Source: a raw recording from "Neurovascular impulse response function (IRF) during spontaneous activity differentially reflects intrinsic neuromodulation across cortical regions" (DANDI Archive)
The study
The authors use widefield imaging of dorsal cortex in awake, head-fixed mice to ask how spontaneous neuronal activity, neuromodulator release and haemoglobin changes relate, while pupil, whisking and body movement track arousal.

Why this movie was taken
It is one of many resting-state recordings (no stimulus), not chosen for its content. Female Thy1-jRGECO1a mouse with a GRAB-ACh sensor; windows over both hemispheres, anterior up (may be rotated or mirrored). Left: population neuronal calcium (jRGECO1a). Middle: acetylcholine (GRAB-ACh). Right: total haemoglobin from reflectance (blood volume). Same field in each; brighter means above that pixel's clip median, not absolute level. Black to white: calcium -4.5 to +12.9% dF/F, GRAB -3.4 to +9.5% dF/F, haemoglobin -3.0 to +6.2 uM. 181 frames, 0-54 s, about 0.3 s apart; in middle and right panels every other frame is interpolated. Single cells are not resolved. Fluorescence is haemoglobin-corrected, but vessel artefacts can remain; motion and bleaching uncorrected. No spatial scale. Behaviour record (2 s means): pupil mostly 27-31% of eye diameter, 38% at 26-28 s, 38-50% at 40-48 s; body movement highest at 40-44 s.

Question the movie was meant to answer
How do calcium, acetylcholine and blood volume vary across cortex at rest, and how do they relate to each other and to arousal?

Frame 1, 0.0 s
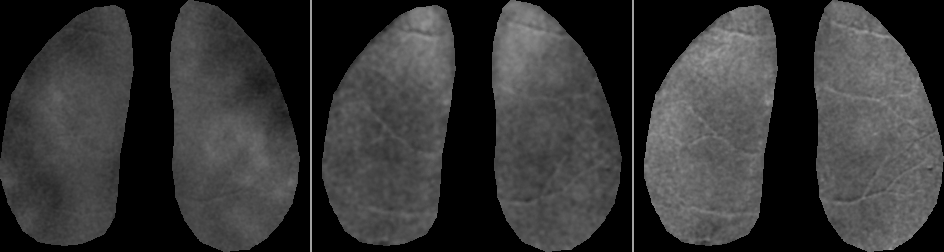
The dorsal cortex of both hemispheres is being followed through three coupled systems. Excitatory, mainly pyramidal neurons carry jRGECO1a, so calcium reports summed population spiking and synaptic drive, including signal from dendrites and axons in the upper layers. GRAB-ACh reports extracellular acetylcholine, which in cortex comes largely from basal forebrain axons whose firing rises with arousal and movement. Total haemoglobin reports blood volume: in other work, active neurons and their neighbours dilate arterioles within about a second or two, while neuromodulators also act on vascular tone. With no stimulus, the recording asks how far these signals share timing and territory, and which follow arousal.

At the start the cortex looks quiet. Calcium sits near its median, with only weak patches: slightly higher activity in central to lateral cortex of one hemisphere, and lower activity in its anterolateral part. Acetylcholine is modestly above median in frontomedial cortex on both sides and nearer median posteriorly, perhaps a regional difference in cholinergic tone, though uncorrected bleaching could raise early values. Blood volume is slightly above median and fairly uniform, with no local surge matching the calcium patches; the fine branching lines follow surface vessels and may partly reflect motion. The mostly small pupil reported over the run fits low arousal.

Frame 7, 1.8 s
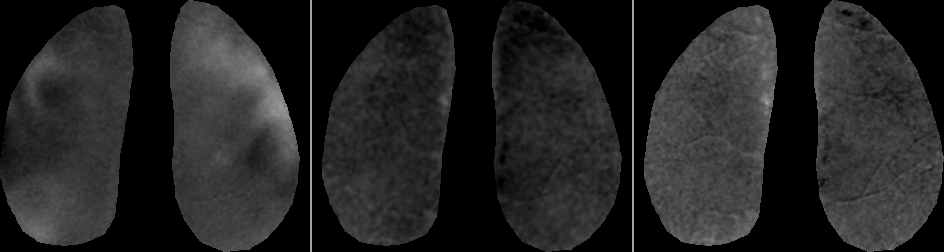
Cortical neurons move from weak, scattered activity to a deeper population swing, while acetylcholine and blood volume crest together and then fall. Over the first second, small calcium patches come and go in a few tenths of a second, often at matching central and lateral sites in both hemispheres, as callosal or shared thalamic input could produce. At 1.5 s, frontal and lateral neurons on both sides drop well below median, sparing a few foci. By 1.8 s one hemisphere rebounds as a frontal-to-lateral band; the other shows only a small anterolateral arc and some posterior activity. Shared silence then renewed firing would fit the slow synchrony of quiet wakefulness, though motion could add to so brief a dip.

Acetylcholine first rises across both hemispheres at 0.6 s, so the frontomedial excess disappears because the rest of cortex catches up. It is below median nearly everywhere by 1.8 s, deepest frontomedially. Blood volume crests at the same 0.6 s and loses about 2 uM by 1.8 s across the whole cortex. No firing of that extent precedes it, so a systemic vascular or pressure fluctuation is likelier than neurovascular coupling. Because the two signals move together, residual haemoglobin error may supply part of the acetylcholine swing. The frontomedial part falls furthest, about 4%, although blood volume falls no more there, so waning basal forebrain release probably contributes.

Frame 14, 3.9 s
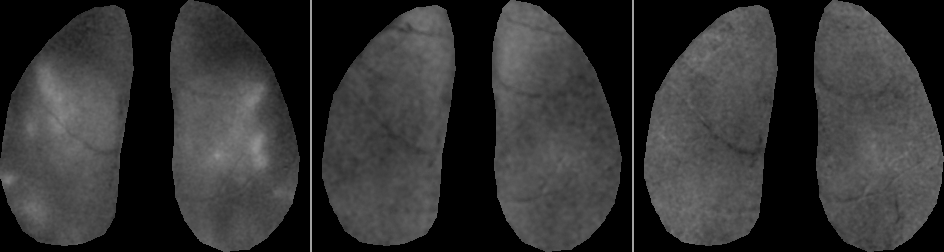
Cortical neurons pass through another round of shared silence and renewed firing, strengthening the case for slow synchronous activity at rest. By 2.1 s frontolateral calcium falls in both hemispheres. The stronger hemisphere then loses activity across most of its central and lateral cortex at 2.4 s, yet by 3.0 s a strong focus ignites in the posterior part of that silent territory, with weaker, patchier activity opposite. It is largely gone by 3.6 s, and a second, more bilateral rise follows at 3.9 s, leaving frontal cortex low. The silence probably reflects shared withdrawal of synaptic drive, and the rebound recurrent re-excitation.

Acetylcholine stays low until about 3.0 s, then recovers first and most in frontomedial cortex on both sides, so this region swings widest in both directions. A faint acetylcholine patch over the 3.0 s calcium focus could be local release or residual correction or crosstalk. Blood volume changes little; a faint rise near that focus by 3.6-3.9 s may be early dilation, but is barely above noise.

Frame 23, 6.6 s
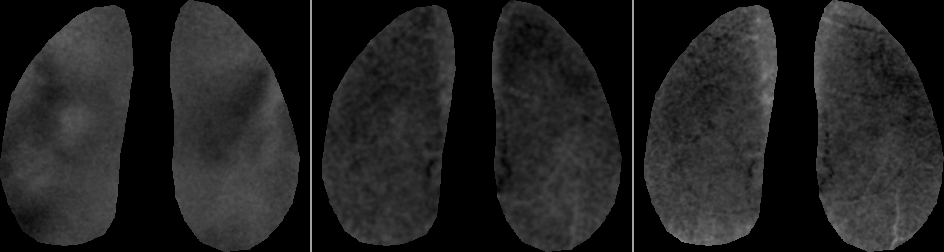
Cortical neurons fire two bilateral central bursts and then settle into weaker, more local activity, while acetylcholine crests with each burst and then drops. At 4.2 s a bilateral frontal-to-lateral calcium band is near its strongest. By 4.8 s only small central foci remain, and at 5.4 s central neurons fire again on both sides, more weakly. At 6.0 s lateral-posterior patches appear on both sides, probably coordinated by callosal or shared thalamic input. By 6.6 s anterolateral cortex is low in both hemispheres, with a central focus on one side.

Acetylcholine rises widely at 4.2 s, most frontomedially, loses its frontal excess at 4.8 s and regains it at 5.4 s. Frontomedial release thus rises and falls with central firing, as a common arousal drive to basal forebrain and sensorimotor cortex could produce. It falls below median by 6.6 s, deepest frontally, as waning release and rapid breakdown by cholinesterase would allow.

Blood volume peaks broadly near 4.8 s, about 0.6 s after the first burst, which could be early dilation. Midline vessels and the veins joining them lose blood at 4.2 s and recover by 4.8 s, however, so movement or venous pressure may contribute. By 6.6 s blood volume has fallen across most of cortex, sparing midline and posterior margins. Acetylcholine shares the frontal low and midline sparing, so residual haemoglobin error may exaggerate its fall.

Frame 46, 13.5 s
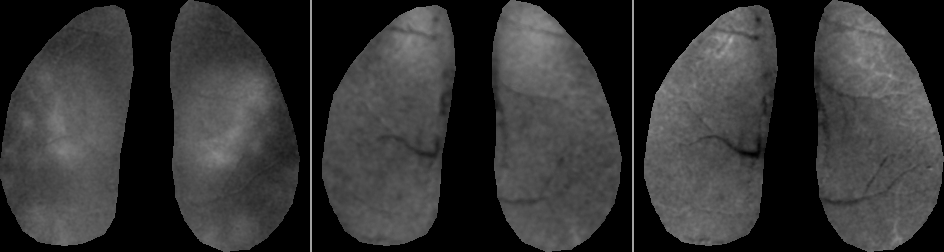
Cortical neurons produce their strongest burst so far without an acetylcholine rise, so intense synchronous firing in lateral cortex does not need a cholinergic surge. Activity is first local and alternates between hemispheres: anterolateral patches on both sides at 7.8 s, a strong lateral patch in one hemisphere at 8.7 s and a lateral-posterior patch mainly in the other at 9.0 s. From 9.6 s lateral cortex fires in both hemispheres, perhaps sensory areas recruited by shared thalamic or callosal input. It peaks at 10.2 s and is largely quiet by 10.5 s. At 13.2-13.5 s neurons in central bands on both sides are active instead, while frontal and far lateral cortex stay low.

Acetylcholine stays low, deepest frontally, through the lateral burst. It turns positive frontomedially at 13.2 s, as the central bands appear, so basal forebrain release probably resumes with central rather than lateral firing.

Blood volume has recovered by 7.8 s. At 11.1 s it is higher frontally and laterally than centrally, which could include dilation after the lateral burst, although the frontal rise was already under way at 10.2 s. At 13.2 s midline vessels and the veins joining them lose blood as the central bands fire, and part of that deficit shows in acetylcholine. Movement or venous pressure could cause this, so residual haemoglobin error or motion probably contributes along those vessels.

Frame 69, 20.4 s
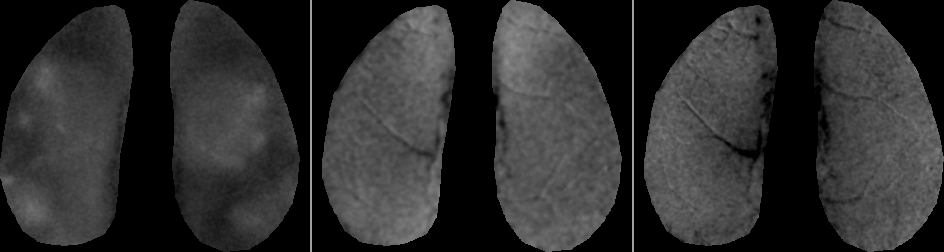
Frontomedial cortex swings repeatedly in acetylcholine, rising with central bursts and staying low through a lateral one. The central calcium bands fade by 14.7 s, and lateral-posterior streaks appear on both sides at 15.9 s. Central neurons fire on both sides at 17.1 s. Paired anterolateral foci at 18.0 s precede an intense lateral burst in both hemispheres at 19.2 s. A second bilateral central burst follows at 20.1 s and has mostly ended by 20.4 s. Such symmetry again suggests callosal or shared thalamic drive.

Acetylcholine is low frontally at 15.9 s, high frontomedially at 16.8-17.4 s with the first central burst, low during the lateral burst and high again at 20.4 s after the second central one. Bursts of basal forebrain release separated by rapid breakdown could produce this, coordinated with central sensorimotor circuits rather than with cortical firing in general. Frontal blood volume does not follow these swings consistently, which weakens residual haemoglobin error as their main explanation.

Blood volume rises broadly from 17.4 s, peaks at 18.0 s and is gone by 19.2 s, so the lateral burst cannot have caused it. Dilation after the 17.1 s central burst or a systemic vascular fluctuation is possible. No local lateral rise is evident by 20.4 s, when midline vessels and the veins joining them lose blood, as they did with the central bands at 13.2 s.

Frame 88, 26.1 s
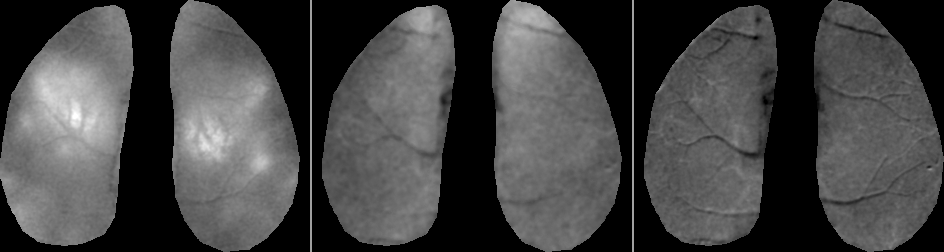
Cortical neurons shift from alternating weak activity to repeated central bursts, each with high frontomedial acetylcholine, building toward a brief coupled arousal event. Lateral calcium is deeply low at 22.2 s, especially in one hemisphere, when frontal acetylcholine is also low. At 22.8 s central neurons fire on both sides as frontomedial acetylcholine surges. Both subside through 24.3-24.6 s and rise together again by 24.9-25.2 s, this time staying high. At 26.1 s central cortex fires twice as strongly on both sides, over a cortex-wide rise. These sites may include limb sensorimotor areas, and the recorded pupil widening from 24-26 to 26-28 s, with raised whisking, fits a brief arousal.

Acetylcholine has been high frontomedially since 25.2 s and does not grow further with the 26.1 s burst, so basal forebrain release may help prepare cortex for it without setting its size. The paired rises at 22.8 and 25.2 s show the two systems engaging within about half a second of each other, too close to say which leads.

Blood volume shows no matching surge yet, as expected if dilation lags. Midline vessels and the veins joining them lose blood at 22.8 and 25.8 s, so small movements or venous pressure changes probably accompany these bursts. Sharp vessel lines across all three signals suggest brain motion, which probably exaggerates the streaks within the calcium foci.

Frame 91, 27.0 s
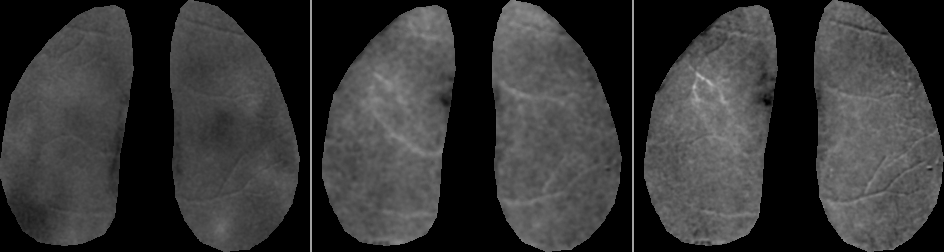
Cortical neurons end the shared burst within about 0.6 s, and a vascular response probably starts in its wake. Calcium falls steeply by 26.4 s and is near median by 26.7 s. By 27.0 s one of the strongest central foci has become a local low, consistent with recurrent excitation giving way to inhibition or withdrawn synaptic drive.

Acetylcholine stays modestly above median but loses its frontomedial excess, so it outlasts the firing and evens out across cortex, as expected if release wanes while sensor and clearance lag.

Blood volume rises slightly, and a small branching vessel brightens progressively over the anterior central cortex of one hemisphere, within the territory that had just fired. Its location, persistence and sub-second delay suggest arteriolar dilation, the clearest candidate for neurovascular coupling so far. The opposite burst site shows no equal response. Long vessels elsewhere reverse contrast, so motion may contribute, and the vessel lines in acetylcholine are probably not release.

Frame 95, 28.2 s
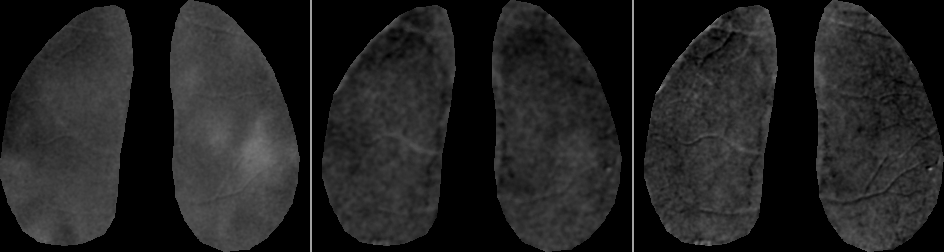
The brief arousal-like state fades: acetylcholine drops while neurons return to small, lopsided activity. Acetylcholine begins to fall frontally by 27.6 s and is below median nearly everywhere by 28.2 s, deepest frontally. Waning basal forebrain release as the pupil narrows again would fit.

Calcium stays weak until 27.9 s, when neurons ignite a central focus in one hemisphere, roughly where activity was low at 27.0 s. By 28.2 s the strongest firing lies more laterally, with little counterpart opposite. This probably reflects local recurrent rebound, since cholinergic drive is falling.

Blood volume also falls by more than 1 uM across cortex, about 2 s after the burst, when functional dilation would be expected to be strong. Noradrenergic constriction or a systemic fluctuation could override it. The branching vessel is still clear at 27.6 s and gone by 28.2 s. It brightens and fades as a whole tree for about 1.5 s, without a dark partner edge such as a shifting vessel leaves, so a short arteriolar dilation remains likelier than motion, perhaps cut off by the cortex-wide fall. That fall has the same timing as the acetylcholine drop, so residual haemoglobin error may deepen the latter.

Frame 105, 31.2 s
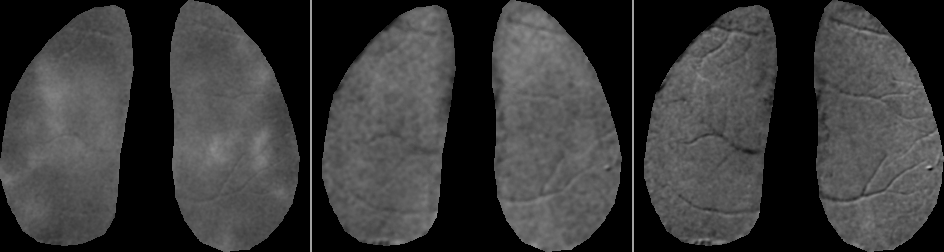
Frontomedial acetylcholine recovers first and only partly, before a wider rise at the end of the interval. At 28.8 s it is above median frontomedially, mainly in one hemisphere, while lateral cortex stays below. Acetylcholine falls again to a cortex-wide low at 30.0 s, then rises through 30.6 s and is raised widely by 31.2 s, most frontomedially. Separate pulses of basal forebrain release would produce this.

Blood volume, already low, falls further at 28.8 s, most along the midline and the large vessels running toward it, and is above median by 29.4 s. These are probably veins, so a brief systemic or venous-pressure change, perhaps with a small movement, seems likelier than local arteriolar constriction. The vessels also darken in acetylcholine, so haemoglobin error or motion may distort its pattern there, although the frontomedial excess lies over low blood volume and supports release.

Neurons keep alternating: moderate central activity at 28.8 s, a one-sided posterior focus at 29.1 s, paired lateral patches at 29.7 s, then broad central firing at 30.3 s, on the rising phase of acetylcholine. Firing drops centrally at 30.6 s and returns by 31.2 s, when acetylcholine is highest. Central bursts therefore again fall near frontomedial rises. No local blood-volume rise matches them.

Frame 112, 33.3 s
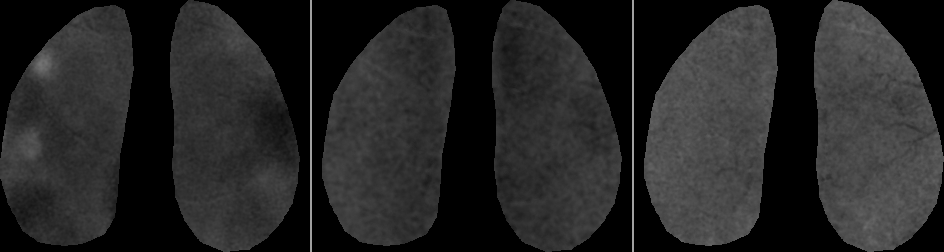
Cortical neurons pass silence from one region to another, often in mirrored sites, as acetylcholine slips back to a low. At 31.5-31.8 s posterolateral cortex, possibly visual, falls silent on both sides while neurons along the lateral margins fire. By 32.4 s those lateral territories are themselves low and posterior cortex has partly recovered, so bursts probably end in local inhibition or lost synaptic drive. Paired anterolateral foci fire at 33.0 s; by 33.3 s only one hemisphere keeps its focus, along with a lateral one, so callosal or shared thalamic drive does not hold the two sides together.

Acetylcholine falls below median frontomedially by 31.8 s, stays slightly low there through 32.4-33.0 s while the rest of cortex is near median, and declines more widely by 33.3 s. No bilateral central burst occurs in this interval, and frontomedial acetylcholine makes no surge, consistent with basal forebrain release waning.

Blood volume drops at 32.4 s along the midline and its joining vessels, then recovers by 33.0 s. This resembles the 28.8 s event but comes without a frontomedial acetylcholine rise or strong central firing, so neither is needed for it. Movement or venous pressure is likelier than neurovascular constriction, and the matching vessel shadows in acetylcholine are probably residual haemoglobin error.

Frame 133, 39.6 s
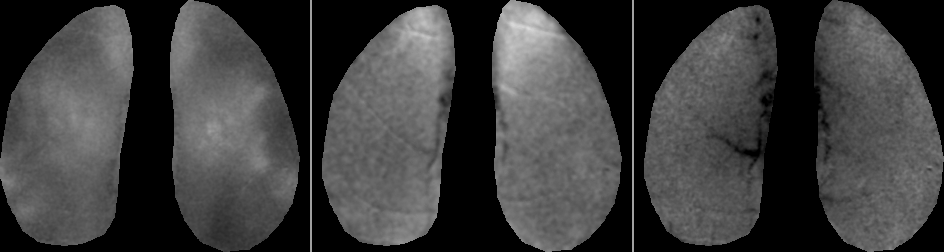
Cortex enters the strongest arousal event so far, as neurons and acetylcholine rise together just after a venous blood drop. Frontal and anterolateral neurons fall deeply silent at 33.6 s; at 34.2 s medial and central neurons fire broadly on both sides, yet frontomedial acetylcholine recovers only to median. Calcium then breaks into patchy lateral and posterior activity, while acetylcholine falls to a deep frontomedial low at 36.0-37.8 s. Acetylcholine has recovered evenly by 38.4 s, when anterolateral foci fire on both sides. By 39.6 s it surges, most frontomedially, as central and frontomedial neurons fire in both hemispheres. A strong basal forebrain burst is probable, just before the recorded pupil widening and movement peak.

Blood volume drops along midline and joining vessels at 34.2 s with broad firing, and again at 39.0 s, before central calcium begins to rise at 39.3 s. The second drop persists in the draining veins at 39.6 s. Coming first, it cannot be a response to the burst. In other awake mice, large draining veins lose haemoglobin at the onset of locomotion, before cortical blood volume rises (PMC11931294), so early movement or a venous pressure change is a likely cause. Frontomedial blood volume is near median at 39.6 s, so haemoglobin error is unlikely to be the main cause of the acetylcholine surge.

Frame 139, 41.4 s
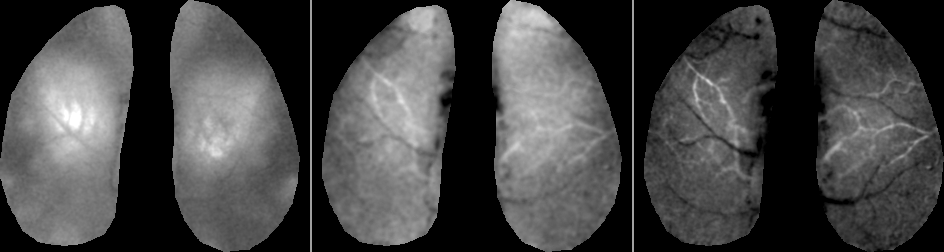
Central cortex on both sides now fires hard and stays active, and arterioles above it appear to dilate. Central neurons are already moderately active at 39.9-40.2 s, then jump within 0.3 s to saturated paired foci at 40.5 s. Firing wanes and partly recovers in one hemisphere, while opposite it declines by about a third yet remains strong at 41.4 s. With body movement peaking at 40-44 s, these are probably limb sensorimotor neurons driven by movement and its sensory feedback. A vessel splits one focus, probably by shading it.

Acetylcholine is high frontomedially before the burst and changes little there afterwards. It more than doubles over the firing central cortex by 41.4 s, while posterior cortex rises little. Local cholinergic release is possible, but the close match to the bright calcium foci means optical crosstalk or uncorrected oxygenation change could contribute.

Branching vessels in both hemispheres gain blood progressively from about 40.5 s, while vessels draining to the midline lose it. The tree in one hemisphere is the same one that brightened at 27.0 s. This arterial pattern, bilateral and growing, supports dilation more than motion and strengthens my 27.0 s reading. Movement, or the early emptying of draining veins seen in running mice (PMC11931294), could account for the veins. Tissue blood volume has not risen broadly. The same branches in acetylcholine are probably residual haemoglobin error, not release.

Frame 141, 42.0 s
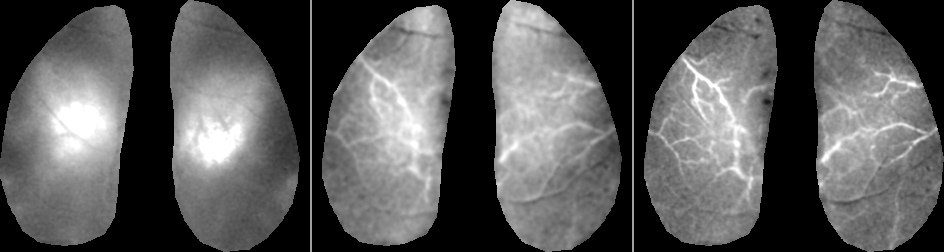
Sensorimotor neurons on both sides reignite, and the vascular response they probably set off spreads from arterioles into the surrounding tissue. Calcium changes only slightly by 41.7 s, then saturates both central foci by 42.0 s, while anterolateral and posterior cortex stay only modestly above median. With movement continuing, renewed motor and sensory drive probably recruits these circuits together.

Branching arteries keep gaining blood, and further branches join on both sides, some well outside the firing foci. Endothelium conducting dilation upstream could explain that reach, as could systemic arousal. Because the growth continues from 40.5 s, it more plausibly follows the earlier burst than this new one. Blood volume in the tissue now also rises across cortex, by 1-2 uM in most places but 3-4 uM over the central firing territories within 0.6 s, most diffusely beside the medial firing territory in one hemisphere. That places the central tissue rise about 1.5 s after firing first saturated. The draining veins lose most of their deficit, through refilling or relief from movement or compression.

Acetylcholine stays raised across much of cortex, suggesting sustained basal forebrain drive. Its arterial pattern sharpens too, and its further rise over central cortex coincides with the tissue blood rise, so haemoglobin error is growing there.

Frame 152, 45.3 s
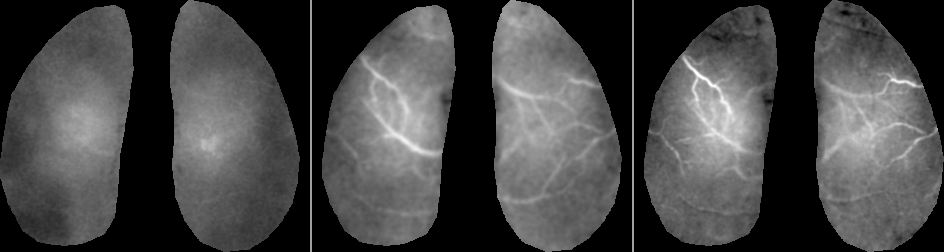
Movement-linked firing continues as repeated bursts and only ends near the close of this interval, while the tissue beneath it shows the clearest neurovascular response so far. Central neurons on both sides saturate through 42.6 s, drop by about a third at 42.9 s and fire strongly again by 43.2 s, with a lateral focus joining in one hemisphere. Around 43.5-43.8 s calcium rises across posterior cortex too, making this the widest recruitment of the movie so far. Both sides still fire strongly at 44.4 s, halve by 44.7 s, rebound at 45.0 s and weaken again by 45.3 s. The recorded movement peak is ending, so sensory feedback and motor drive probably stop.

Blood volume fills the tissue between the branching arteries, over one firing focus more than the other, and stays near its ceiling from 42.6 to 44.4 s. This place, and a rise trailing the onset of sustained firing at 40.5 s by about 1.5 s, suggest functional dilation reaching arterioles and capillaries; because firing repeats, the peaks give no reliable lag. Tissue blood subsides by 45.3 s, leaving the arteries still filled and frontal cortex low, perhaps through redistribution.

Acetylcholine crests broadly around 43.8-44.1 s, posterior cortex included, as calcium also becomes cortex-wide, then declines, consistent with waning basal forebrain drive. Its saturated patch mirrors blood volume, so that part is probably haemoglobin error; smooth vessels reaching the midline are probably veins whose oxygenation changed.

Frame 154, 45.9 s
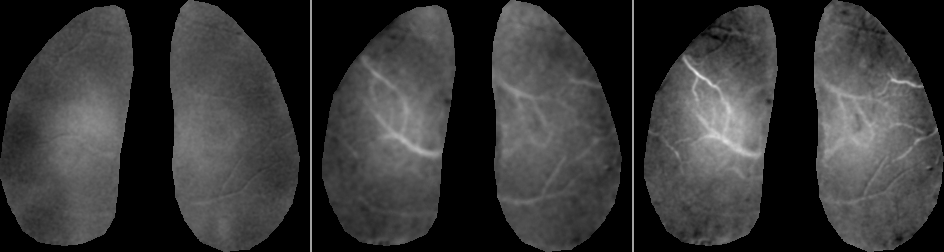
The cortex is coming off the movement-linked state: acetylcholine is clearing while blood appears to move from arteries into veins. Acetylcholine falls steadily across both hemispheres, frontal and posterior cortex included. Tissue blood volume changes much less, so this is probably a true decline as basal forebrain release wanes and cholinesterase acts, rather than mainly haemoglobin error. The pupil record stays wide to 48 s, so acetylcholine seems to fall before pupil-linked arousal ends.

Central neurons quieten on both sides by 45.6 s, with a small posterior focus in one hemisphere. By 45.9 s the opposite hemisphere partly regains its central activity, a weak, one-sided rebound.

Lateral arterial branches lose contrast, as expected if dilation relaxes, while a large vessel draining to the midline gains blood. Veins probably fill late, after arterioles and capillaries. Shadowed vessel edges, even in calcium, suggest that motion contributes. Blood volume under one burst site remains raised, outlasting the strong firing.

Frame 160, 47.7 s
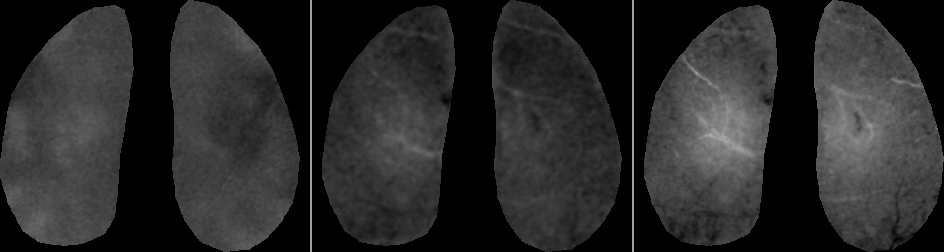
The cortex returns to alternating silence and brief firing while acetylcholine drains away and blood volume lags behind both. Posterolateral neurons fall silent on both sides at 46.2 s. By 46.5 s central cortex fires in both hemispheres, with a sharp focus and a lateral-margin spot on one side, and it is weak again by 46.8 s. At 47.1 s the silence is posteromedial, deeper in one hemisphere, perhaps retrosplenial cortex, and it has lifted by 47.4 s. Shared thalamic or callosal drive switching on and off probably explains these often mirrored, sub-second events.

Acetylcholine has fallen to near median by 46.2 s, pauses around the 46.5 s burst and then resumes its decline, lowest frontally by 47.7 s. The burst brings no surge, so central firing is not always matched by strong release. Basal forebrain release is probably waning even though the recorded pupil stays wide to 48 s. In other mice, cholinergic axon activity precedes pupil dilation and falls during constriction (PMC5105162), so a pupil that narrows late is not surprising.

Arterial branches fade, while a vein draining to the midline and the central tissue on both sides stay blood-filled, most over one former firing focus. Arterioles probably recover tone before capillaries and venules empty. Frontal blood volume recovers only briefly at 46.8 s and is low again by 47.7 s, so it may deepen the frontal acetylcholine low somewhat.

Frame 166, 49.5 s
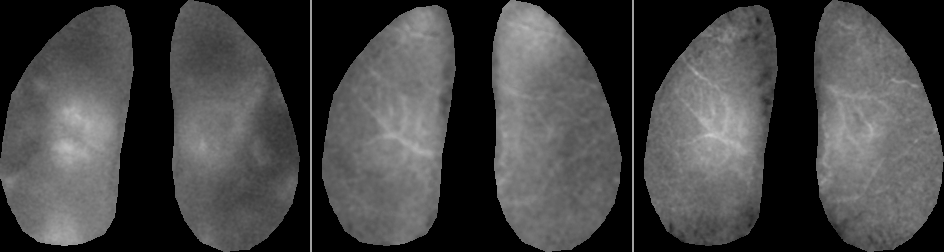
Acetylcholine reverses its long decline as central neurons on both sides fire again, so cortex briefly re-enters an arousal-like state. The recorded pupil has narrowed but is still about 35% at 48-50 s, above its earlier range, and whisking and body movement rise slightly. Acetylcholine stays low through 48.6 s, then surges by 49.2 s, most in frontomedial cortex of one hemisphere. Blood volume rises across cortex in the same samples, frontal cortex included, but frontal rises of that size earlier brought no comparable surge. A renewed basal forebrain burst is therefore likely, with some haemoglobin error possible; interpolation prevents saying whether release or firing came first.

Before this, neurons at the lateral margin of one hemisphere fire alone at 48.3 s beside silent central cortex. Both central territories ignite at 48.9 s, then differ: one grows into paired foci by 49.5 s and gains a posterior patch, while the other dips at 49.2 s and is recovering by 49.5 s, with its lateral cortex low.

Central blood volume subsides until 48.6 s, then rises on both sides by 49.2-49.5 s, more over the stronger focus. The clearest vessels are the vein draining to the midline and its fine tributaries, while the arterial branches gain almost nothing. Early tissue dilation is possible on top of the cortex-wide rise. The same vein in acetylcholine is probably haemoglobin or oxygenation error.

